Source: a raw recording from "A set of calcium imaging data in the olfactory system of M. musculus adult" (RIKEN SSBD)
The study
Two-photon GCaMP imaging in living adult mice of olfactory sensory neurons, their axon terminals in olfactory bulb glomeruli, and mitral/tufted cells, comparing activity during nasal airflow (natural breathing, artificial sniffing or continuous flow) and during odors at several dilutions.

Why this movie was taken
It is one recording of many in the collection, not chosen for what it shows. A tracheotomized mouse, artificially sniffed (one cycle per 0.6 s, inferred), is given limonene 1:100 (dilution inferred from the file name). GCaMP3 (brighter when calcium rises) is in mitral/tufted cells; the signal is inferred to be dendrites in glomeruli. Both panels show the same 509 x 509 µm field, 1.99 µm per pixel. Left: fluorescence in gray. Right: dF/F against the mean of 48-53 s, blurred; black no change, red +30%, yellow +80%, white +150% or more, blue -25%, cyan -50%. 88 frames, 0.429 s apart, 39.9 to 77.3 s of an 81 s recording, 3-frame running mean. Odor onset is not recorded; about 55 s is inferred from other trials. No motion or bleaching correction; single sniffs are not resolved, and fast flicker or banding may be aliasing.

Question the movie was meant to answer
Does mitral/tufted calcium signal change around the odor presentation, and if so where, when and in which direction?

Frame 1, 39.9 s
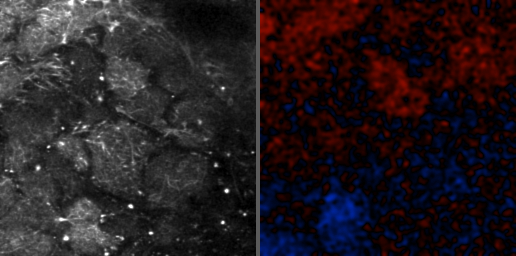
Mitral and tufted cells, the output neurons of the olfactory bulb, are shown here where they receive their input. Each usually sends one apical dendrite into a single glomerulus and branches there into a tuft. In the mouse, sensory axons expressing the same odorant receptor converge on that glomerulus and excite the tuft with glutamate, while periglomerular and short-axon cells supply inhibition. GCaMP3 therefore reports calcium entering the tufts during synaptic drive and spiking, and a fall would suggest that tonic or sniff-driven activity has been suppressed. The tufts pack into rounded glomeruli roughly 80-130 µm across, with fine processes inside them and darker seams between that probably hold vessels and juxtaglomerular cell bodies lacking the sensor.

Limonene should reach only some receptor types, so the test is which glomeruli gain or lose calcium. At 39.9 s, probably well before odor, the system is at rest but not silent: a pair of adjoining glomeruli sits slightly above the later reference level, while a glomerulus across the field sits modestly below it. Artificial sniffing alone can drive the bulb through airflow-sensitive sensory neurons, so such differences may be ongoing activity. The broader split between the two halves of the field could instead be sniff-scan aliasing or slow drift.

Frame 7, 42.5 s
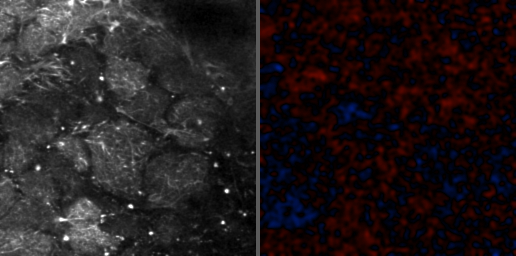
The tufts are fluctuating around rest, with no lasting gain or loss of calcium. The glomerulus that sat below reference returns close to it within about a second, and the raised adjoining pair fades more unevenly. Those differences were therefore brief rather than fixed, and the weakening of the split between the two halves argues against slow drift as its main cause.

A different glomerulus, beside the large central one, rises weakly at about 41.6-42.0 s and has nearly settled by 42.5 s. Because this rise fills one glomerulus, it could be a short burst of shared input to sister mitral and tufted cells, perhaps airflow-driven or spontaneous. The central glomerulus is faintly raised at 40.3 s and again at 42.0 s. That spacing is close to the roughly 1.5 s beat expected from 0.6 s sniffs sampled every 0.43 s, so it may be aliased sniff-locked activity. Later odor responses will have to outlast and exceed these fluctuations.

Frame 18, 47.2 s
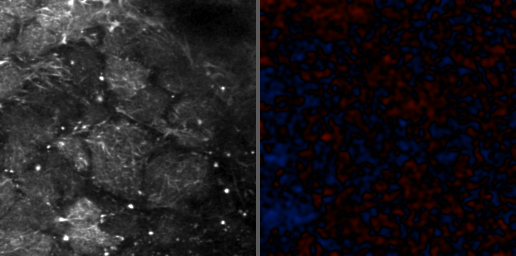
The tufts are still at rest, and calcium rises and falls weakly in different glomeruli without building into a sustained response. The large central glomerulus is slightly raised at 43.3 s and again at 45.1 s, while its right-hand neighbour dips by a few percent around 44 s. At 46.3 s two other glomeruli rise by 6-8%, then largely settle by 47.2 s.

The changes follow glomerular outlines, which suggests shared drive to sister mitral and tufted cells rather than a field-wide shift. Much of this is probably sniff-driven: since 39.9 s the central glomerulus, the brightest tuft and several others have swung by 2-3% at the 1.5 s beat expected from 0.6 s sniffs sampled every 0.43 s. The 3-frame averaging damps such a beat about fivefold, so the true sniff-linked modulation is probably larger. The strongly modulated glomeruli share nearly one phase once the delay of a top-to-bottom scan is allowed for, which fits a common airflow input arriving with each sniff. A dip in one glomerulus while its neighbour is raised is therefore not evidence of lateral inhibition.

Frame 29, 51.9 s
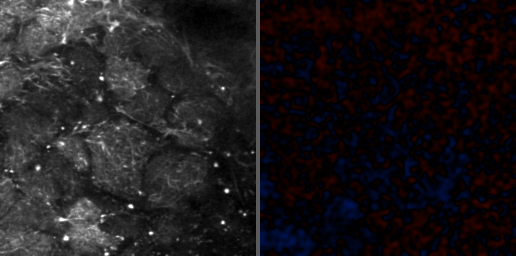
The tufts remain at rest, with calcium rising and falling weakly and no glomerulus holding a gain or loss. Tissue near the brightest tuft, at the field's edge, swings through about 10%: part of it is below reference at 47.2-48.9 s, above it by 50.2 s, and partly below again at 51.9 s. The large central glomerulus also reverses, dipping at 48.9 s and over part of its area at 50.2 s, then rising at 51.1 s. Such reversals fit brief, probably airflow-driven input better than lasting excitation or inhibition.

At 50.2 s the signs vary in broad, weak bands that cross glomerular borders. One frame spans about 0.7 of a sniff, so glomeruli scanned early and late are caught at different points of the same sniff. This scan delay accounts for most of the timing differences between distant glomeruli, without their needing different preferred sniff phases. Most of this interval also supplies the reference, so its near-zero average is built in. The useful result is the size of the resting fluctuation, about 2-3% (SD) in most glomeruli, which an odor response must exceed.

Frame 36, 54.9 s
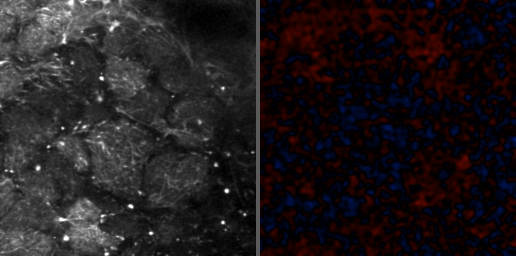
The tufts still show no lasting odor response just before the inferred onset, but two adjoining glomeruli give the clearest opposition so far. The one beside the upper right of the large central glomerulus is raised by 5-6% at 52.4 s and again at 53.7-54.1 s, while its inner neighbour falls about 5% below reference at 53.7 s. The rise fades by 54.5 s; the dip lingers at that time and settles by 54.9 s. The glomeruli around the brightest tuft also dip at 53.7-54.1 s, then recover.

The paired changes follow glomerular borders, and the two lie at nearly the same height. If the laser scans along the bands seen earlier, they were sampled almost together, so scan timing alone cannot explain their opposite signs. Over the whole period before odor the inner glomerulus does run about a quarter of a sniff out of step with the phase shared by most others, although its modulation is weak. Neighbours can therefore differ somewhat in preferred sniff phase. Local inhibition could contribute, but a brief opposition does not show it.

At 54.9 s the glomerulus to the right of the central one and part of the upper field rise by a few percent. Only persistence would distinguish this from resting fluctuation.

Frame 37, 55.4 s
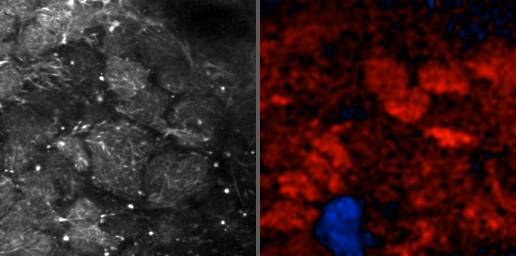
The mitral and tufted cells now respond, almost certainly to limonene arriving near the inferred onset. Within one frame, calcium rises by roughly 15-30% in several glomeruli while the brightest tuft, at the field's edge, falls by about 10-15%. The rise fills two touching glomeruli above and to the right of the large central one, a dimmer glomerulus beside them, and patches to the central one's left. The central glomerulus and its right neighbour rise only 6-8%, so a stronger early response there at 54.9 s is not confirmed.

This glomerulus-by-glomerulus pattern suggests that limonene excites some receptor channels. The falling tuft probably lost tonic or sniff-driven activity, through weaker sensory input or through periglomerular or short-axon inhibition; it was among the most sniff-modulated units before odor, and its sharp outline argues against a field-wide shift. A band rising about 30% occupies only the lower edge of another glomerulus, perhaps a separate small glomerulus or a bundle of dendrites. Averaging blurs the onset by about one frame and may understate both changes; persistence is still untested.

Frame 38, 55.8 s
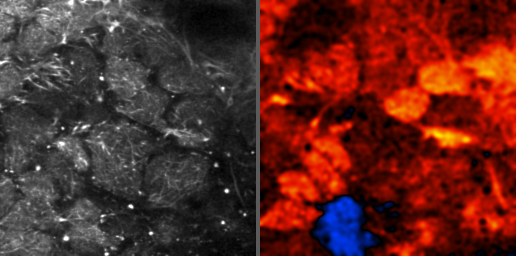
The odor response is strengthening and becoming more selective. Calcium more than doubles, to about 45-50% above rest, in the lower of the two touching glomeruli, the dim glomerulus beside it and tissue at the adjoining field edge. The dendritic band reaches about 65%, yet the glomerulus bordering it rises only to about 13%, so the band probably belongs to a separate, strongly driven unit. A glomerulus at upper left and a thin dendrite-like process at the right side join in.

Limonene-sensitive receptor channels are probably driving these tufts while neighbours receive little net excitation. A 3-frame average turns a sudden step into a two-frame doubling, so most of this growth need not mean recruitment over successive sniffs, although the excess over a doubling hints at buildup.

The upper touching glomerulus barely grows, at about 15%, so grouping it with its partner was premature. Its drive may be weaker or curtailed by inhibition, and because it was strongly sniff-modulated before odor, part of this small change may be its ongoing rhythm. The bright tuft falls further, to about 20% below rest, making a single-frame fluctuation less likely and suppression more likely. The central glomerulus still responds only weakly, at about 10%.

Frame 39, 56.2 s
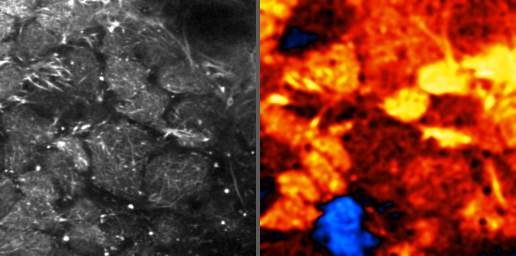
The odor response grows across nearly every excited tuft while staying selective. The lower touching glomerulus, the dim one beside it and the adjoining edge tissue reach about 85-95% above rest, and the dendritic band about 100%. In the dim glomerulus each increment exceeds the last, about 15, 31 and then 46 points. A 3-frame average would turn a sudden step into three equal increments, so excitation is building over more than one frame, through successive sniffs, GCaMP3's own rise or both. The upper-left glomerulus, with fine dendrites inside it, roughly doubles to 55-65%; its weaker start suggests later or slower drive than on the right.

The upper touching glomerulus rises modestly, to about 25%. The central glomerulus and the one bordering the band gain only about 15-20%.

Suppression deepens to nearly 30% in the bright tuft. Its fall has come in almost equal steps, as a sudden loss of calcium would after averaging, so the tuft probably switched off faster than its neighbours switched on. A second glomerulus, above the excited upper-left one, slips a few percent below rest after a slight rise at 55.4 s. Local inhibition from its active neighbour is possible, but so is lost sensory drive, and this small fall is so far only one frame.

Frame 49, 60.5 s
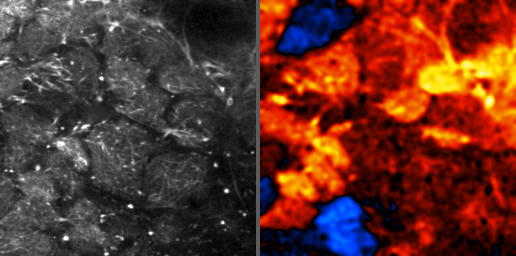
The odor response peaks near 56.7-57.1 s, then splits by glomerulus. At peak the dim glomerulus reaches about 125% above rest, the dendritic band about 115% and the lower touching glomerulus about 100%, well past their 56.2 s levels, so excitation built up over roughly a second. By 60.5 s the dim glomerulus has fallen to about 85%, the band to 60% and the lower touching glomerulus to about 45%, less than half its peak; the upper-left glomerulus and thin process also weaken. The patches left of the central one lose least, about a tenth to a fifth. A ring-shaped soma beside the edge tissue, probably a tufted cell, rises to at least 150%, the top of the measurable range, and is still near 120% at 60.5 s.

The central glomerulus and the one bordering the band peak at about 25% and fade. They gain more light than the darkest tissue does, so out-of-focus fluorescence is probably not the whole cause.

Suppression fades much less. The bright tuft reaches about 30% below rest and stays at 25-30%, and the upper-left dip spreads to fill its glomerulus, so it was a real, slower suppression. Another area at the left edge joins.

These different time courses argue against simple odor withdrawal or bleaching. Receptor adaptation, presynaptic inhibition of sensory terminals and slowly building interneuron inhibition are all plausible.

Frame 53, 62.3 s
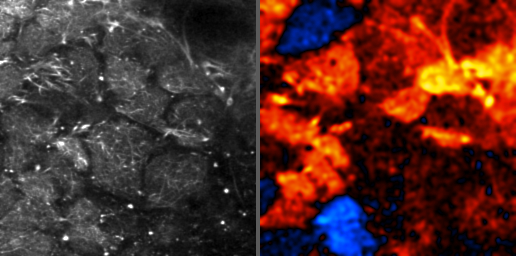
The limonene response is slowly waning but still being driven. The lower touching glomerulus falls from about 46% to 37% above rest, and the patches left of the central glomerulus, which had declined least before, now lose 10-20 points. The dim glomerulus slips by about a tenth, to 76%, and becomes patchier inside, while the neighbouring soma falls from about 120% to 100%. GCaMP3 typically loses half its signal within about a second of calcium falling, so such a shallow decline over 1.8 s suggests that sensory input and firing continue at reduced strength. Receptor adaptation or presynaptic inhibition could weaken that input; after a 30 s odor in other mice, habituation of glomerular responses was mainly peripheral (PMC4585128).

The bright tuft remains about 25-30% below rest, and the upper-left suppressed glomerulus shows no recovery. Suppression therefore outlasts the fading of nearby excitation. Persistent interneuron inhibition or lost sensory drive would allow this, and in other glomeruli suppressed mitral/tufted calcium was nearly always matched by suppressed glutamate input (PMC8059884), which favors lost drive.

The central glomerulus, its right neighbour and the one bordering the dendritic band lose about half their weak elevation and drift toward rest; a drop below baseline is not established.

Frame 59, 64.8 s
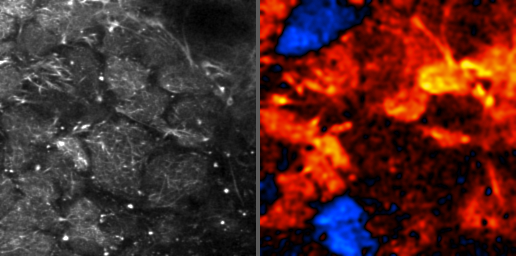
A late, local rise now joins the waning limonene response. In the sparsely labelled tissue toward the lower right, the thin dendrite-like process driven at onset had sunk to about 10% above rest by 62.3 s, but climbs again to 25-30% by 64.0-64.8 s, while the diffuse tissue beside it rises from about 13% to 24%. Such a second, slow rise during continued odor drive could reflect input building up again or release from inhibition. Focal drift bringing the process into view is also possible, though the diffuse rise alongside it makes calcium entry more likely.

Elsewhere the strongly driven units keep fading: the dendritic band falls from about 50% to 35% and the upper-left excited glomerulus from about 40% to 27%, while the dim glomerulus loses proportionately less. Suppression also diverges. The bright tuft holds within a few percent, at 22-25% below rest, the upper-left suppressed glomerulus deepens to about 25% below rest in its lower part, and the lower-left corner drifts back toward rest. Inhibition or lost sensory drive is therefore probably changing locally, glomerulus by glomerulus, rather than through one bulb-wide signal.

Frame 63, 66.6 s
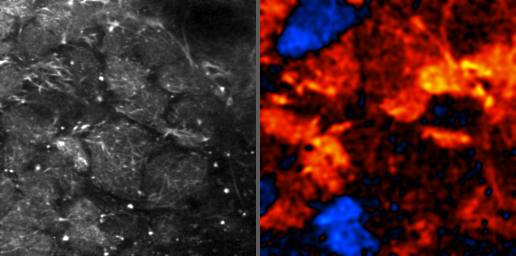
The excited tufts keep losing calcium slowly, with no sharp drop to mark the end of the odor. The dim glomerulus eases from about 64% to 57% above rest, and among the patches left of the central glomerulus the outermost falls fastest, from about 26% to 14%, leaving a more active core near 38%. The dendritic band, by contrast, almost holds its level. Output is therefore probably waning at different rates in different units, through adaptation or presynaptic inhibition, rather than following a common loss of odor.

The late lower-right response is short-lived. Its thin process and the diffuse tissue beside it dim together from about 65.7 s, the process falling to roughly half by 66.6 s. A brief burst of weak drive fits, but focal movement remains possible.

The bright tuft eases only slightly, to just over 20% below rest, and the upper-left suppressed glomerulus barely changes, so suppression relaxes much less than excitation fades. The glomerulus bordering the band now dips slightly below reference in places, too weakly to call inhibition.

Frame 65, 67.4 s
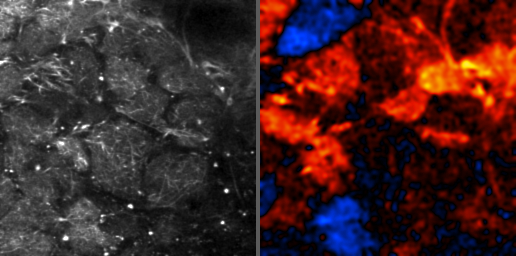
The limonene response keeps waning, now mostly in the tufts of the middle and lower field. The active core left of the central glomerulus loses calcium in both steps, from roughly 38% to 25% above rest, and the dendritic band, which had held its level, also weakens by 67.4 s. The dim glomerulus and the upper-left excited one change little. Drive to individual units is probably still falling at different rates, but several lower-field areas dip together, so some of this fall could be sniff-phase aliasing on top of the slow decline.

The central glomerulus loses its faint elevation and slips slightly below reference along its left and lower side. The loss of weak drive or scattered light from its fading neighbour fits better than new inhibition. The glomerulus bordering the band returns to rest, so its earlier dip was only flicker.

The bright tuft, at about 17-23% below rest, and the upper-left suppressed glomerulus stay low, so suppression still outlasts the weakening excitation. Since the response passed its peak, the bright tuft's sniff-linked swing has been only about a quarter of its size before odor, while the dim glomerulus's has grown about fivefold. The suppressed tuft has therefore probably lost activity that each sniff used to drive.

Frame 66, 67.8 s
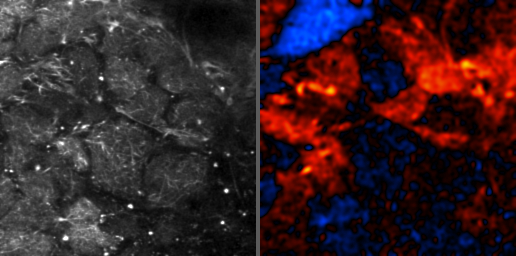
The limonene response now drops abruptly, perhaps because the odor is ending, although one step cannot exclude a sniff-linked fluctuation. Within 0.43 s the dim glomerulus falls from about 52% to 34% above rest, the lower touching glomerulus and the dendritic band also fade, and the thin process on the right nearly returns to rest. The upper touching glomerulus, only modestly excited throughout, slips about 5% below reference. Most of these tufts are probably losing sensory drive together, unlike their earlier, staggered waning.

The bright tuft recovers from about 17% to roughly 5% below rest, so its suppression is closely tied to the odor, as feedforward inhibition or an odor-induced loss of sensory drive would be. The upper-left suppressed glomerulus instead deepens and fills more evenly, so the two suppressions probably have different sources or kinetics.

In the upper-left excited glomerulus, diffuse signal nearly halves while a few thick dendrites brighten slightly. The outermost patch at lower left also rises while its neighbours fall. Persistent firing in individual cells or a slight focal shift could explain both.

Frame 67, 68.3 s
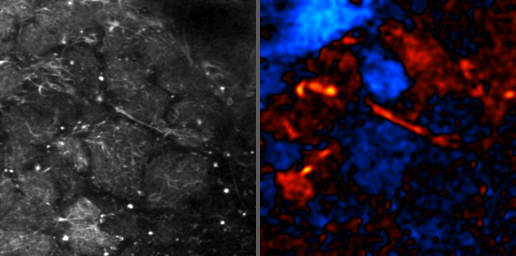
The limonene response is collapsing, and a second, larger drop makes odor offset much more likely than a sniff-linked dip. In 0.43 s the dim glomerulus falls from about 34% to 11% above rest, the lower touching glomerulus reaches rest, and the neighbouring soma loses over half its signal. Sensory drive has probably stopped, letting calcium clear from the tufts.

The bright tuft returns to about rest, again tying its suppression to the odor. The upper touching glomerulus instead sinks to about 20% below rest and the upper-left suppressed one deepens and spreads, perhaps through inhibition outlasting excitation or through adapted sensory input.

A straight dendrite along the central glomerulus's border stands out at about 35%. The outermost patch at lower left, strongly excited by the odor but faded to under 10% by 67.4 s, rises again to about 20% as the patches beside it fall. This second rise resembles an offset response, as in mitral/tufted cells that signal falling concentration (PMC6397952). The dendrite also sharpens in raw fluorescence, so a focal shift remains possible, but the tissue makes no matching sideways step.

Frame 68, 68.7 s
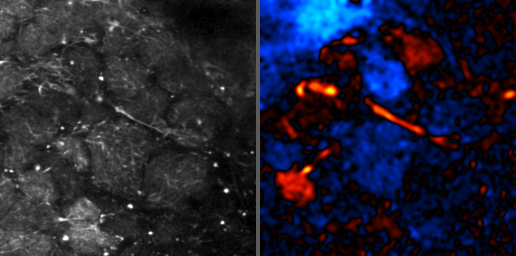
The excited tufts have nearly finished their collapse, which now looks like a completed offset. The dim glomerulus is within a few percent of rest and the neighbouring soma nearly so. What persists of the diffuse excitation, about 15% above rest, is confined to the glomerulus above the dim one. That remnant could be calcium still clearing, the sensor's slow decay or weak residual drive.

Loss of calcium now outlasts excitation: the upper-left suppressed glomerulus deepens to about 40% below rest at its core, and the upper touching one holds near 20% below. The central glomerulus dips to about 10% below. Lingering periglomerular or short-axon inhibition, or adapted sensory terminals, could cause this. The bright tuft stays near rest, so recovery is not shared.

The dendrite along the central glomerulus strengthens to about 50%, the lower-left glomerulus climbs to nearly 30%, and the thick upper-left dendrites persist. Calcium rising in selected structures after the odor ends would be an offset response. A focal shift could also sharpen the dendrites, and could exaggerate the deeper suppression too.

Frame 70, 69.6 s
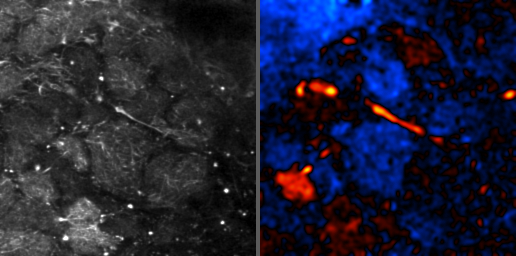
The excited tufts are still settling toward rest, while the suppression that followed odor offset has begun to lift. The remnant in the glomerulus above the dim one shrinks from about 15% to under 10% above rest, which fits calcium clearance and sensor decay better than continuing drive. The upper-left suppressed glomerulus recovers from about 40% to 25% below rest, and the upper touching glomerulus also eases. Inhibition that outlasted the odor is probably fading, or adapted sensory terminals are recovering, although the central glomerulus remains about 10% low.

The bright tuft, at rest through 69.1 s, rises to roughly 8% above it at 69.6 s. Rebound from suppression is possible, but this group fluctuated widely before odor, and this is one frame.

The dendrite along the central glomerulus brightens further to about 60% at 69.1 s and holds, and the lower-left glomerulus climbs slowly to about 30%, while the thick upper-left dendrites dim slightly. Gains that continue to build a second after the collapse fit delayed firing at offset at least as well as a focal shift, but cannot exclude the shift.

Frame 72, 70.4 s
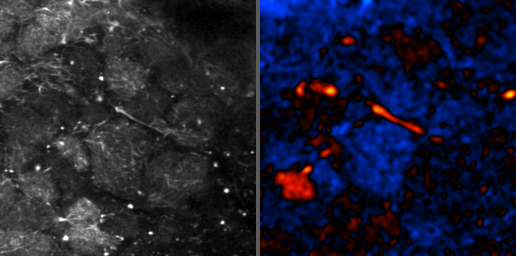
The suppression left after the odor is lifting quickly. The upper-left suppressed glomerulus climbs from about 25% to 10% below rest, and the upper touching glomerulus comes back from about 16% to 5% below, over 0.9 s. The dendrite along the central glomerulus fades over the same time, from about 60% to below 50%, and the thick upper-left dendrites lose about a third of their excess. Lifting suppression and fading offset gains therefore run roughly together, so their timing does not separate real calcium changes from a focal shift that is relaxing. If real, the losses are reversing as periglomerular or short-axon inhibition decays or as adapted sensory terminals recover and sniff-driven input returns.

The central glomerulus does not share this recovery and stays roughly 10% low. The lower touching glomerulus, the band and the glomerulus bordering it have also settled about 10% below rest. The tissue to the central one's right stays at rest, so uniform bleaching does not explain this.

The bright tuft's rise fades back to rest by 70.4 s, which fits its resting fluctuation better than sustained rebound. The dim glomerulus is at rest, while the lower-left glomerulus remains raised by more than 25%.

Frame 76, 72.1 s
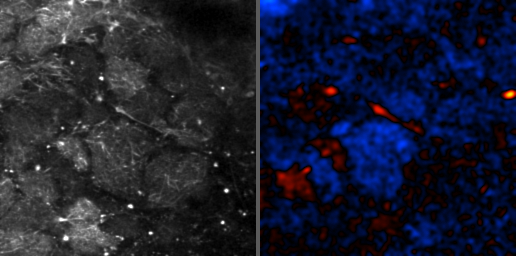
The bulb is close to rest after limonene, and the structures that stood out at offset are now fading. The dendrite along the central glomerulus eases from about 48% to 27% above reference at its crest, one of the two thick upper-left dendrites nearly disappears, and the lower-left glomerulus falls from roughly 27% to 10%. Their shared, gradual decline over seconds fits slow calcium clearance after delayed firing at offset, or tissue drifting back toward its original plane; a sideways drift of less than a micrometre does partly reverse over these seconds.

The central glomerulus does not recover with them and stays roughly 11-14% low within its own outline. Nor is it alone: the lower touching glomerulus and one of the patches left of the central one are about as low, and the band slightly less so, while the bright tuft, the dim glomerulus and the central one's right neighbour sit at rest. Lingering local inhibition or adapted sensory terminals reducing tonic input fit this selective shortfall better than uniform bleaching.

The remnant above the dim glomerulus merges into the flicker by about 71.7 s, so its excitation has ended. A patch left of the central one is weakly raised at 72.1 s, no more than resting fluctuation.

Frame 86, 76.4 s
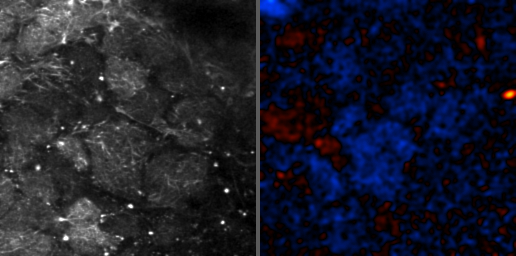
The mitral and tufted cells are back near rest, and the last traces of the offset are disappearing. The dendrite along the central glomerulus fades step by step from about 27% to barely above reference, blurring in raw fluorescence too, and the lower-left glomerulus falls quickly to about 5%, lingers there, then vanishes by 76.4 s. Over 4 s is long for GCaMP3 decay alone, so either delayed firing at offset tapered off slowly or the tissue is returning toward its original plane. A tiny spot at the right edge stays about 45-50% above reference; it was also bright during odor, so it may be a persistently active process rather than displaced tissue.

The central glomerulus stays roughly 8-12% below rest with no clear trend, as do the lower touching glomerulus and the dendritic band. Its course differs from that of the dendrite on its border, which suggests that lingering inhibition or reduced sensory input, rather than focus alone, keeps it low; weak bleaching could contribute.

A left-side glomerulus rises about 5% at 76.4 s, within resting fluctuation. The weak excess in a patch left of the central glomerulus persists, so baseline is not fully restored.

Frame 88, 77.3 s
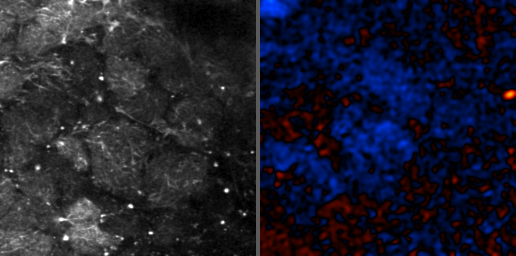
The mitral and tufted cells remain near rest, and their weak changes now resemble the fluctuation seen before odor. The left-side glomerulus holds its rise of about 5% at 76.9 s, then becomes patchy and weaker at 77.3 s, so it was no new response. As it fades, tissue along the lower edge, including the bright glomerulus there, rises about 5-7% while the upper touching glomerulus and tissue around it dip about 10%. This low-high split crosses glomerular borders and fits sniff-phase aliasing better than fresh input.

The central glomerulus stays roughly 5-10% low, lowest in its upper part, and the lower touching glomerulus and the band stay about 8-10% low. Lingering inhibition, reduced sensory input or weak bleaching all remain possible, though the bright tuft and the central one's right neighbour are not low. The patch at the upper-left corner, strongly excited during odor, stays about 20-25% low, and the spot at the right edge stays bright.

Overall, calcium changed selectively after about 55 s: some glomeruli were excited and others suppressed, and most returned close to rest after the inferred offset near 68 s.

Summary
Mitral and tufted cells send dendritic tufts into glomeruli, where sensory axons excite them and local interneurons inhibit them. Before about 55 s, the tufts' calcium fluctuated by a few percent, much of it at the beat expected from artificial sniffs, with most glomeruli in step once scan timing is allowed for. At 55.4 s several glomeruli rose together while the brightest tuft fell about 10%, reaching about 30% below rest by 56.7 s. Excitation built over about a second to a peak near 56.7-57.1 s, at roughly 100-125% above rest in the strongest glomeruli and at least 150% in one soma, then waned at different rates, probably through adaptation and inhibition. A second glomerulus, at upper left, lost calcium more slowly from 56.2 s. At 67.8-68.7 s excitation collapsed and the brightest tuft recovered, probably because the odor ended. The upper-left suppression deepened to about 40% below rest, then mostly lifted by 70.4 s. By 77.3 s most tufts were near rest, though the central glomerulus and several others stayed 5-10% low.

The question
Yes. Calcium changed in both directions, selectively by glomerulus. Rises and the brightest tuft's fall appear at 55.4 s and are sustained at 64.8 s, along with the upper-left suppression. Their size and duration far exceed the fluctuation before 55 s. At 68.7 s excitation has nearly ended, but suppression remains in the upper-left and upper touching glomeruli.

The movie answers where and in which direction clearly, but when only partly. Odor timing is inferred, so true latency is unknown, and averaging blurs each step. A second limonene recording of the same field repeats the excited, suppressed and offset patterns almost exactly, so they are locked to the stimulus; without a blank-air trial, limonene itself is still the likely cause rather than a proven one. A focal shift at offset is not excluded.

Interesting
1. Suppression had two time courses. The brightest tuft fell with excitation and recovered at offset, while the upper-left glomerulus fell later and stayed low longer. Both were among the most sniff-modulated units before odor, and that modulation shrank by more than half in the brightest tuft and the upper-left core during odor, then returned. Lost sniff-driven input is therefore a good candidate, as in other glomeruli where suppressed calcium followed suppressed glutamate (PMC8059884). I am confident in the timing but unsure of the cause. Imaging sensory terminals together with tufts, then silencing periglomerular or short-axon cells, would separate these.

2. The glomerulus bordering the dendritic band rose only about 25% at peak and was near 10% at 64.8 s, while units around it were strongly excited. Its receptor may be only weakly sensitive to limonene, or inhibition may cancel its input, and out-of-focus light may supply part of the rise. A concentration series with terminal imaging and local GABA receptor block would test it.

3. A dendrite beside the central glomerulus and a lower-left glomerulus brightened at offset (68.3-69.6 s) and faded over seconds. The lower-left glomerulus had been excited early in the odor and had faded, so this was a second rise. Both recur at offset in the second limonene recording, and no sideways step accompanies them. An offset response is therefore at least as likely as a focal shift, which would have to repeat with each odor. A calcium-insensitive marker, volume imaging and varied odor durations would decide.

